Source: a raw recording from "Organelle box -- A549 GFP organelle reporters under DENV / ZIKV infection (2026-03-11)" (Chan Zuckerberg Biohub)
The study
Live A549 human lung adenocarcinoma cells, each well carrying one GFP-tagged organelle marker, were imaged in 3D every 6 h on a spinning-disk confocal, as two uninfected replicate wells or after adding Dengue or Zika virus. This marker was filmed in 9 Dengue, 9 Zika and 17 uninfected fields.

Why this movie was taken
It is one field of the Zika well (D6) in a systematic collection for comparing organelles with and without infection; it was not chosen for what it shows. Left panel: GFP-tagged GOLGA2, a Golgi marker, as a maximum projection that may not span the whole cell depth, shown with gamma 0.7 and fixed contrast; the brightest parts can saturate. Right panel: label-free phase of the same field, one plane, reconstructed from brightfield. Scale 0.353 µm per pixel. Only 4 frames, at 0, 6, 12 and 18 h after the first; filming began a few hours after virus addition, dose not given. No channel reports which cells are infected. Cells can move, divide or detach unseen between frames. Bleaching, drift and focus are not corrected.

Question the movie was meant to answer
Do the GOLGA2 signal and the cells' shape, number or condition change over 18 h in the Zika well, and if so how, compared with uninfected wells?

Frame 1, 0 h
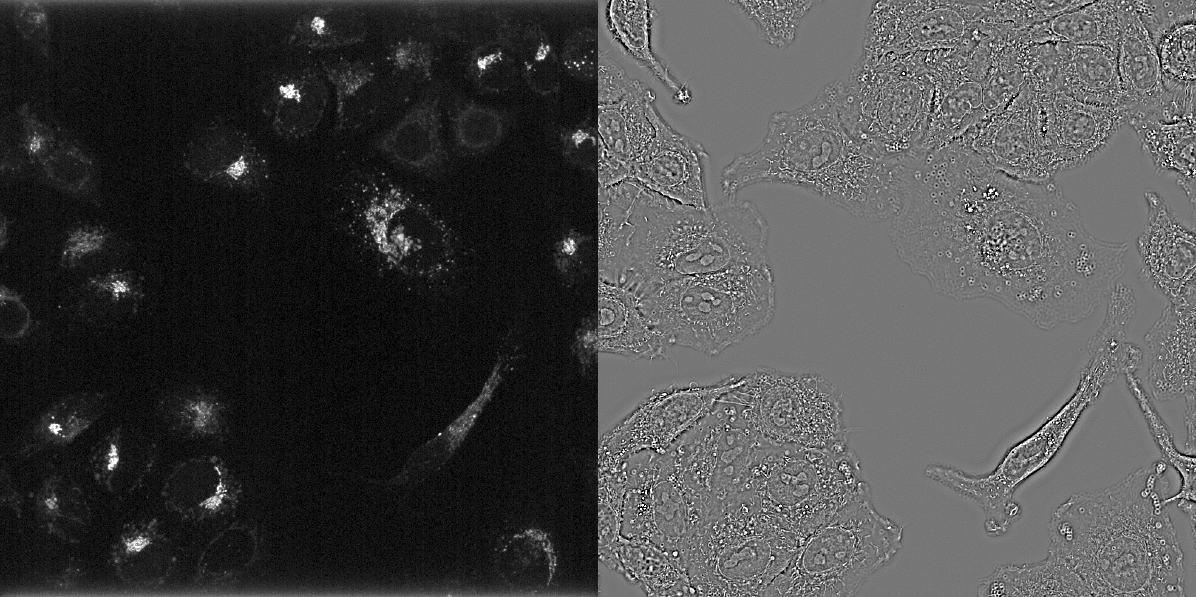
These A549 lung epithelial cells use the Golgi to process and sort proteins arriving from the ER. GOLGA2 (GM130) is a matrix protein on its cis face, where it helps tether incoming vesicles and link stacks into a ribbon. In most interphase cells, dynein carries Golgi membranes along microtubules toward the centrosome, so the ribbon gathers beside the nucleus. Zika depends on this pathway: in other work, it replicates on remodelled ER membranes, buds into the ER lumen, and matures as virions pass through the Golgi, where furin cleaves prM. The movie asks whether Golgi organisation and cell condition change as infection could proceed.

At this start, a few hours after virus addition, most cells look healthy, spread in cohesive islands with clear nuclei and nucleoli and open substrate between them. Many hold GOLGA2 in a compact juxtanuclear cluster, some drawn out into ribbon-like strands. Variation already exists. One very large, flat cell has a broad field of fragments massed along one side of its nucleus and partly over it. A rounded cell at the upper right border holds only separate puncta, as a cell in or near mitosis would. A thin spindle-shaped cell has diffuse signal along its body, and several cells show only a faint haze around the nucleus, probably reflecting uneven reporter expression or targeting; uninfected wells contain such hazy cells too. Infection cannot be assigned to any of them, and scattered Golgi alone is not evidence of it.

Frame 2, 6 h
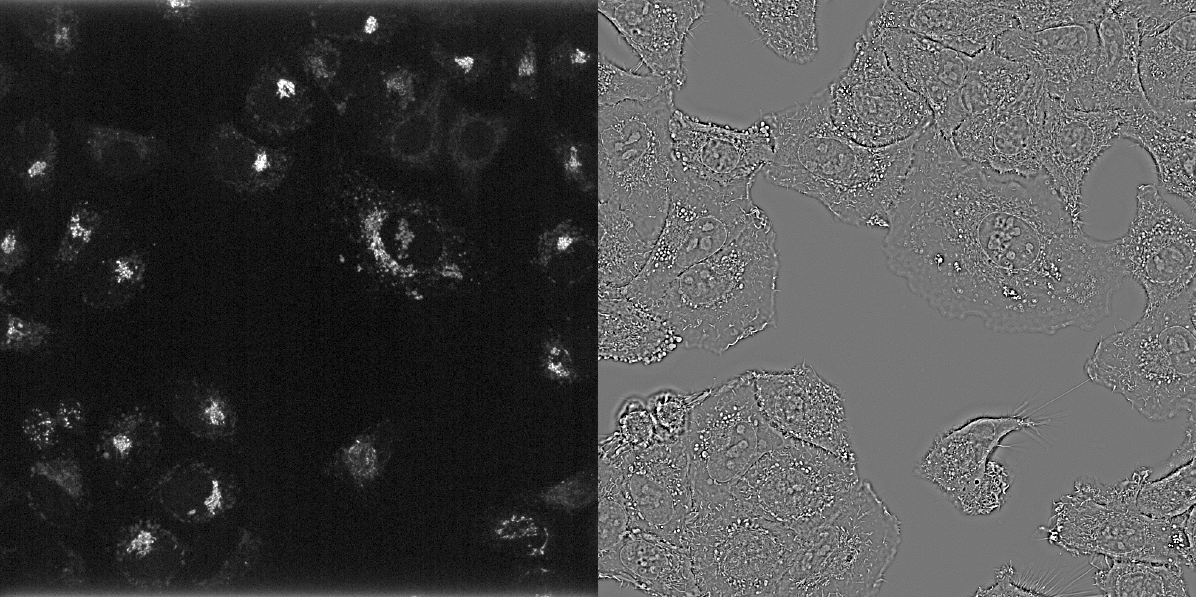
The population keeps spreading and moving, with Golgi organisation largely preserved and no clear sign of virus damage. At the upper edge of the lower-left island, a pair of small, rounded cells now sits side by side, each with scattered GOLGA2 puncta, where a cell with a compact Golgi lay before. They are probably new daughters: in mitosis, CDK1 phosphorylates GM130, vesicle tethering weakens and the ribbon disperses (PMC6754406), then is rebuilt after division. The division itself fell between frames.

The spindle-shaped cell, if it is the same one, has shortened and broadened, leaving thin retraction fibres and holding its dim GOLGA2 around the nucleus. A cell now bridges the left and upper islands. The giant flat cell stays well spread, and much of its GOLGA2 now lines one side of the nucleus as a loose arc, with a separate patch over the nucleus. Fragments still lie farther out, although some of the outlying spots coincide with dense granule clusters and may not be Golgi. Elsewhere most Golgi remain juxtanuclear: about a fifth of cells have a clearly broken-up cluster, close to the share in uninfected fields at this time (16%). Early infection without visible Golgi change remains possible.

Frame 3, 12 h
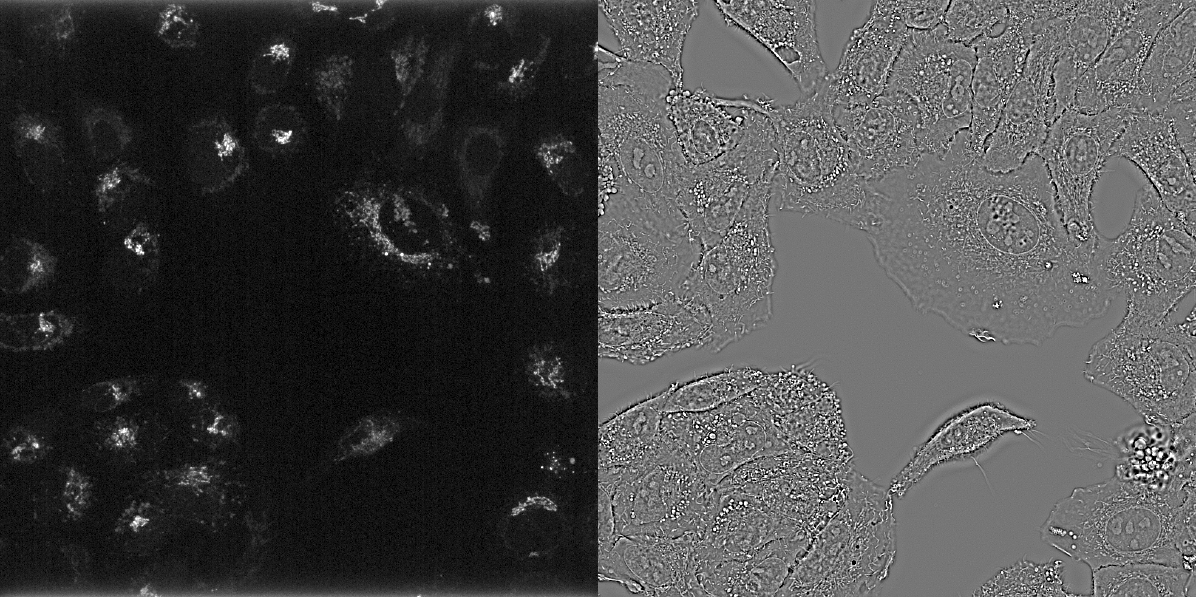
The population keeps spreading and crowding, but its Golgi is loosening and one cell now appears to be dying. Beside the right-hand cells, it has become a cluster of rounded blebs with fine retraction fibres, its GOLGA2 reduced to several puncta and a larger blob. This fits apoptosis, in which caspases in other systems cleave golgins and the Golgi is taken apart (PMC4635215). Zika could trigger it, but one cell does not settle the cause.

Most Golgi stay beside the nucleus, yet in nearly half of the cells (14 of 29) the bright cluster is now split into pieces, against 5 of 26 six hours earlier and about 11% of cells in four uninfected fields at the same time. Uninfected cells keep bright, compact Golgi under the same repeated imaging, so bleaching alone would not explain it. Infection could loosen ribbon links, but focus or a difference between wells remains possible.

The rounded pair in the lower-left island is no longer distinguishable. Spread cells with juxtanuclear Golgi now line that edge, consistent with post-mitotic recovery. In the upper island, two smaller cells with compact Golgi occupy the place of one large cell and are probably its daughters. The giant cell holds its GOLGA2 closer to the nucleus: about a quarter of it now lies more than 3 µm from the nuclear edge, down from nearly half. The isolated cell re-elongates, probably cycling through extension and retraction as it migrates.

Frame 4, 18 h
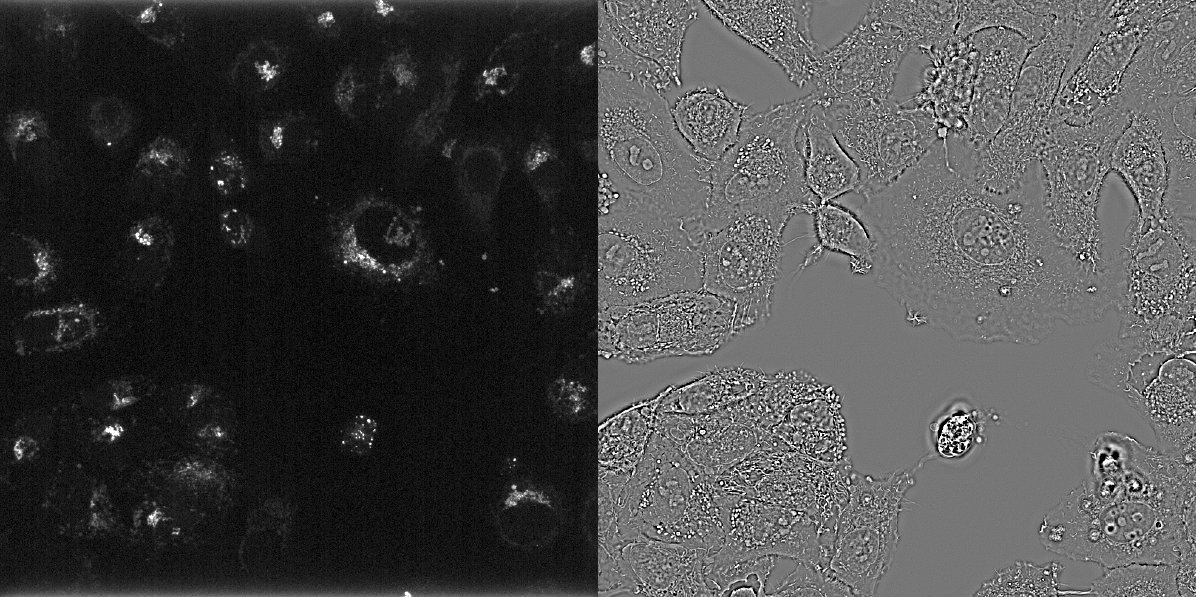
Cell death becomes more common while other cells still appear to divide. The isolated spindle cell has collapsed into a small, dense, granular sphere with shed fragments beside it, and its diffuse GOLGA2 is now discrete puncta. Apoptosis is likely: the rounded, probably mitotic cells in uninfected wells keep a smooth rim instead. A blebbed body with retraction fibres now lies in the upper island, with only dim, dispersed GOLGA2. The earlier dying cell is no longer a bleb cluster, and dense remnants sit on its neighbour, which still keeps a GOLGA2 crescent; round inclusions over that cell could be engulfed debris, debris lying on top, or its own vacuoles.

Left of the giant cell, two small cells joined at a narrow contact carry GOLGA2 puncta around their nuclei, where one cell held a compact Golgi. They are probably new daughters rebuilding their ribbons. The giant cell keeps its GOLGA2 in a crescent against its nucleus.

Most other cells keep juxtanuclear Golgi, so there is no uniform dispersal, but many clusters remain split (7 of 24 cells, against about 12% in uninfected fields), and the summed Golgi signal is about a fifth lower than at the start. The deaths fit Zika toxicity: a second field of this well has five blebbed or collapsed bodies now, whereas four uninfected fields show none clearly within view. Without an infection marker, and with one Zika well, the cause is still not proven.

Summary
A549 cells hold the Golgi beside the nucleus through dynein-driven transport on microtubules, with GOLGA2 helping tether vesicles and link stacks. This layout depends on cell cycle, spreading and survival, and Zika uses the same secretory route to mature.

At 0 h most cells were spread in islands with compact juxtanuclear GOLGA2, while some had only perinuclear haze, one rounded border cell had puncta, and one giant cell had a broad field of fragments beside its nucleus. At 6 h two small rounded cells with dispersed puncta probably marked a recent division. By 12 h they could no longer be told from spread neighbours, another probable daughter pair lay in the upper island, and many Golgi clusters had split. One right-hand cell had broken into blebs, with GOLGA2 in puncta, probably by apoptosis. At 18 h the isolated cell had collapsed into a granular sphere with discrete puncta, and a blebbed body lay in the upper island. Another probable daughter pair had appeared left of the giant cell. The giant cell drew its Golgi in around the nucleus, an arc being visible from 6 h.

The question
Yes, with limits: Golgi and cell condition both change in the Zika well, and in ways not seen in four uninfected fields (two wells). GOLGA2 stays juxtanuclear in most cells, with no uniform dispersal. But the share of cells with a split bright cluster goes from 13% and 19% (0 and 6 h) to 48% and 29% (12 and 18 h), leaving aside dividing, dying and giant cells. A second Zika field rises to 42–50% from 6 h on; uninfected fields pooled stay at 11–18%. Summed Golgi signal falls by 21–25% over 18 h in both Zika fields and changes by −10 to +13% in the uninfected ones, so bleaching alone is an unlikely cause. Probable deaths appear at 12 and 18 h here; the second Zika field has five dying bodies at 18 h, the uninfected fields none clearly within view. Growth continues: cell cover rises from about 66 to 78%, and Golgi clusters from 25 to about 30, within or slightly below the uninfected range. This fits a delayed Zika effect; in A549 cells, the time to damage depends strongly on dose (PMC9431523). It is not proof: there is one Zika well, fields may overlap, focus is uncorrected and no channel marks infected cells.

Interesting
1. The giant cell's GOLGA2 draws in while the cell stays flat: the share more than 3 µm from the nuclear edge goes from 46–47% (0–6 h) to 28% and 25% (12 and 18 h), though its signal also dims by about a third. Some outlying spots coincide with dense granules and may not be Golgi, and one patch overlies the nucleus throughout. Changing microtubule organisation or recovery after an abnormal division could explain it, as a guess. An uninfected field also has a giant cell with dispersed Golgi, so that state needs no virus. Frequent imaging with tubulin, centrosome and DNA labels would test the cause.

2. At 18 h, the cell beside the vanished bleb cluster carries dense bodies and rounded inclusions but keeps its Golgi crescent. It may be engulfing a dying neighbour, which could in principle pass viral material on. Alternatively, debris merely sits on top, or the cell is making its own vacuoles, as reported for Zika in other cells (PMC7697661). Confidence is low. Membrane and lysosome labels with viral-antigen staining would distinguish these.

3. The clusters split by 12 h, when only one cell here is clearly dying, so Golgi loosening may precede death or be independent of it. Infection could unlink the ribbon, or Golgi stress could remove GOLGA2, which proteasomes degrade in other stressed cells (PMC6972958). A focus or well difference would be the dull alternative. Confidence is moderate for the pattern, low for the cause. Viral-antigen and endogenous GM130 staining in the same cells would test it. The haze-only cells, by contrast, occur in uninfected wells too and probably reflect uneven reporter expression or targeting.

